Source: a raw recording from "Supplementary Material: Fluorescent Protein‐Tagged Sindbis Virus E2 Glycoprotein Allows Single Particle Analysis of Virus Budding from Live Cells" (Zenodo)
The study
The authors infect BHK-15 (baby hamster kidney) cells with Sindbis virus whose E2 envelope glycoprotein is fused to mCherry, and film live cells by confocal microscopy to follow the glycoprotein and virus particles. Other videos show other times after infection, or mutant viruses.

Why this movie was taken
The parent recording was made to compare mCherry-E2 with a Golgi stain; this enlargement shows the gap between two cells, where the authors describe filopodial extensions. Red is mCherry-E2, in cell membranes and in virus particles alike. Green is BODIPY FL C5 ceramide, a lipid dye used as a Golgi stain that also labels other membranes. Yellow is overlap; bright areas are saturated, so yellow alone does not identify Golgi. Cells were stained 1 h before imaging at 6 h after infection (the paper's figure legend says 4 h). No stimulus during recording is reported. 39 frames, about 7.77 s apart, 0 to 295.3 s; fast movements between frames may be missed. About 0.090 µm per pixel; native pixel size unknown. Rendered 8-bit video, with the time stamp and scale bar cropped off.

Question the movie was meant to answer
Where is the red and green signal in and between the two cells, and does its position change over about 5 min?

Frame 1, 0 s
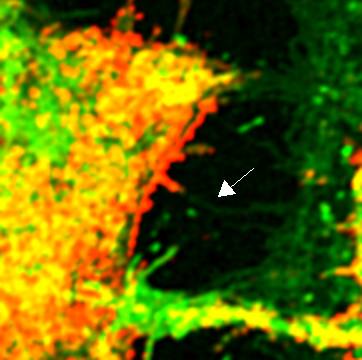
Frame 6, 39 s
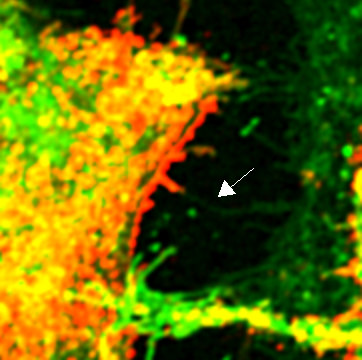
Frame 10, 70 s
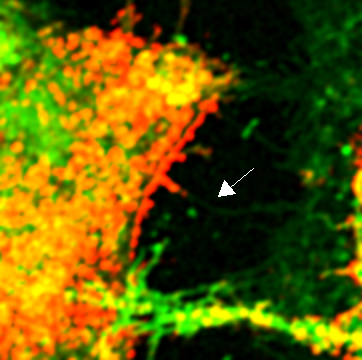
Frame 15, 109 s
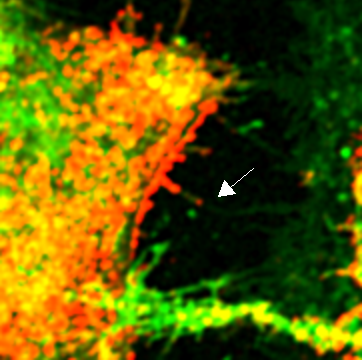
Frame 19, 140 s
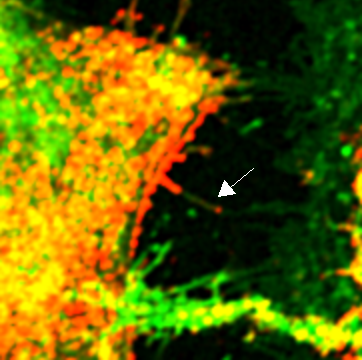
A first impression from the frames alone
The E2 tip retraces a strand that existed before it moved. Seen: the faint strand runs to the stub's end at 0 s, including its bend, and from 85 to 295 s the E2 tip follows that line while the stalk behind it carries more label. Inference: three processes fit: a filopodium growing along or pulled by the neighbour's strand; E2 entering an existing E2-poor tube, so that nothing is growing; or an E2 patch carried on moving actin. The second is not excluded, because the strand's owner was assigned only by its dim label. Established: retrograde actin flow carries bound virus along protrusions in other cells (PMC2518865), and Sindbis induces intercellular extensions in Vero cells (PMC5158078).

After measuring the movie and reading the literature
Infected cell's protrusion grows along an existing strand
In one event, a thin finger tipped with virus protein advances about 5-6 µm from an infected cell along a faint membrane strand that already crossed the gap, probably as a second tube beside it.

The decisive tests, membranes of different colour in the two cells, an actin label and a laser cut, cannot be run here. Who owns the strand, and whether it guides or pulls anything, therefore stay untested. What follows is one event in one movie.

Filopodia of alphavirus-infected cells carry the virus's surface protein. Here an E2-rich stub sends a fine, bright-tipped process into the gap between two cells. The first reader noticed that its route was laid out in advance by a faint lipid-stained strand. That is correct. Before the tip moves, the strand exceeds every parallel background line in 12 of 12 frames, and it joins a filament continuous with the dim opposite cell. The tip leaves at about 93 s, advances 3.9 µm in about 70 s, hovers, slips back and advances again (calculated). Over frames 13-36 it keeps within 0.07 µm rms of the old strand; the stub's straight axis would miss by 0.38 µm. When the tip slips back, the strand is still there.

Does E2 merely fill an existing tube? Lipid signal rises about 1.6-fold at 10 of 10 positions, on average within one frame of the red tip's arrival, and persists after it passes. That favours added membrane. Later the stalk sits about 0.35 µm off the old line, and green, but hardly red, is skewed towards that line, increasingly with separation (r=0.74, 20 frames). Against this, background is brighter on the same side, two frames are skewed the other way, one shows almost nothing, and the tubes are never resolved apart. Two adjacent tubes remain the best reading, not a demonstrated one.

A lone virus particle, nearest to the authors' wording, does not account for the red stalk and lipid rise, though a virion may ride at the tip. A retraction fibre as track is not excluded. The file is an enlarged, rendered 8-bit excerpt. Display scaling, interpolation or a small drift could not create a moving tip with a step that follows it, but smoothing could hide or exaggerate the fine skew. If the source view combined several depths, which is not stated, strand and stalk could overlap in projection without touching.

Sindbis-infected Vero cells make extensions without membrane continuity; how they grow out is called unclear. Neuronal nanotubes are bundles with tips from opposite directions, and fly cytonemes guide each other. What may be new is one live case of an infected cell's process retracing an existing strand. A second candidate was inconclusive, and the other movie cannot test it.

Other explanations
1. E2 ENTERS ONE EXISTING E2-POOR TUBE, nothing grows (about 0.12). For: exact retracing; side-by-side evidence is near the resolution limit. Against: the lipid step, since lipid in a continuous tube should already be spread along it; the green skew. A tube widened as membrane is pushed in would explain the step but not the skew.

2. A VIRUS PARTICLE OR E2 PATCH CARRIED ALONG THE STRAND, the authors' wording (about 0.1). For: compact tip. Against: a lone particle leaves no continuous red stalk or lasting lipid rise; both are seen. A virion may still ride on the growing tip.

3. TRACTION by the neighbour's strand (variant of the preferred reading, not separable). Against strong pulling: no obvious shortening of the right-hand strand and a backward step.

4. GROWTH ALONG A RETRACTION FIBRE OR ADHESIVE TRAIL on the glass, from either cell (about 0.25 within the preferred reading). For: the strand barely moves laterally for 90 s. No depth or adhesion data.

5. OPTICAL, RENDERING OR DISPLAY ARTEFACT (about 0.05). The strand, track and lipid step survive tests of drift, bleed-through and brightness changes. The side-by-side skew is the part most exposed.

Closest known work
NEAREST OPENED: PMC5158078 (biology) and PMC6341166 (structure).

PMC5158078 (opened): Sindbis E2-mCherry in Vero cells. Extensions come only from infected cells, contact neighbours, show no membrane continuity, and lengthen as the infected cell moves away from a stable contact. Differs: here the tip itself advances along a strand.

PMC6341166 (opened by passages): neuronal nanotubes that look single by light microscopy are bundles with tips from opposite directions; extension between opposing cells is hypothesised. Differs: uninfected neuronal cells, cryo-EM, no live growth along a strand in the passages read.

PMC11796390 (opened by passages): alphavirus extensions form by 'active outgrowth or by movement of the infected cell', mechanism unclear; no neighbour's strand as track in the passages read.

PMC9203819 (opened by passages): fly cytonemes from opposing cells extend, retract, touch at tips and shafts, and guide each other, live. Not viral.

PMC4690852 (opened by passages): the same movie, read as particles on filopodial extensions.

PMC4785137 (review, opened by passages) summarises Sherer 2007: MLV bridges start from the target cell. The original, PMC2628976, could not be opened.

PMC3369929 and PMC3788765: abstracts only.

LEFT AS NEW: one live case in which an alphavirus-infected cell's process retraces an existing strand.

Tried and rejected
A single-step fit for the green front agreed weakly with the tip (r=0.25, two outliers in frames 38-39). Per-position timing over frames 1-27 replaced it (r=0.95); this change and window were chosen after seeing the data. The step at the last position (x 228) lags red by 3 frames because the tip hovers there. 1 of 25 frames with a measurable value did not show green behind the tip above green ahead. The first ridge trace caught a granule at about (197, 213); a continuity trace replaced it. The fit in a check used a stalk template from frames 22-35, which already contains the old strand. The second candidate process did not clearly follow a strand. S1B cannot test this.

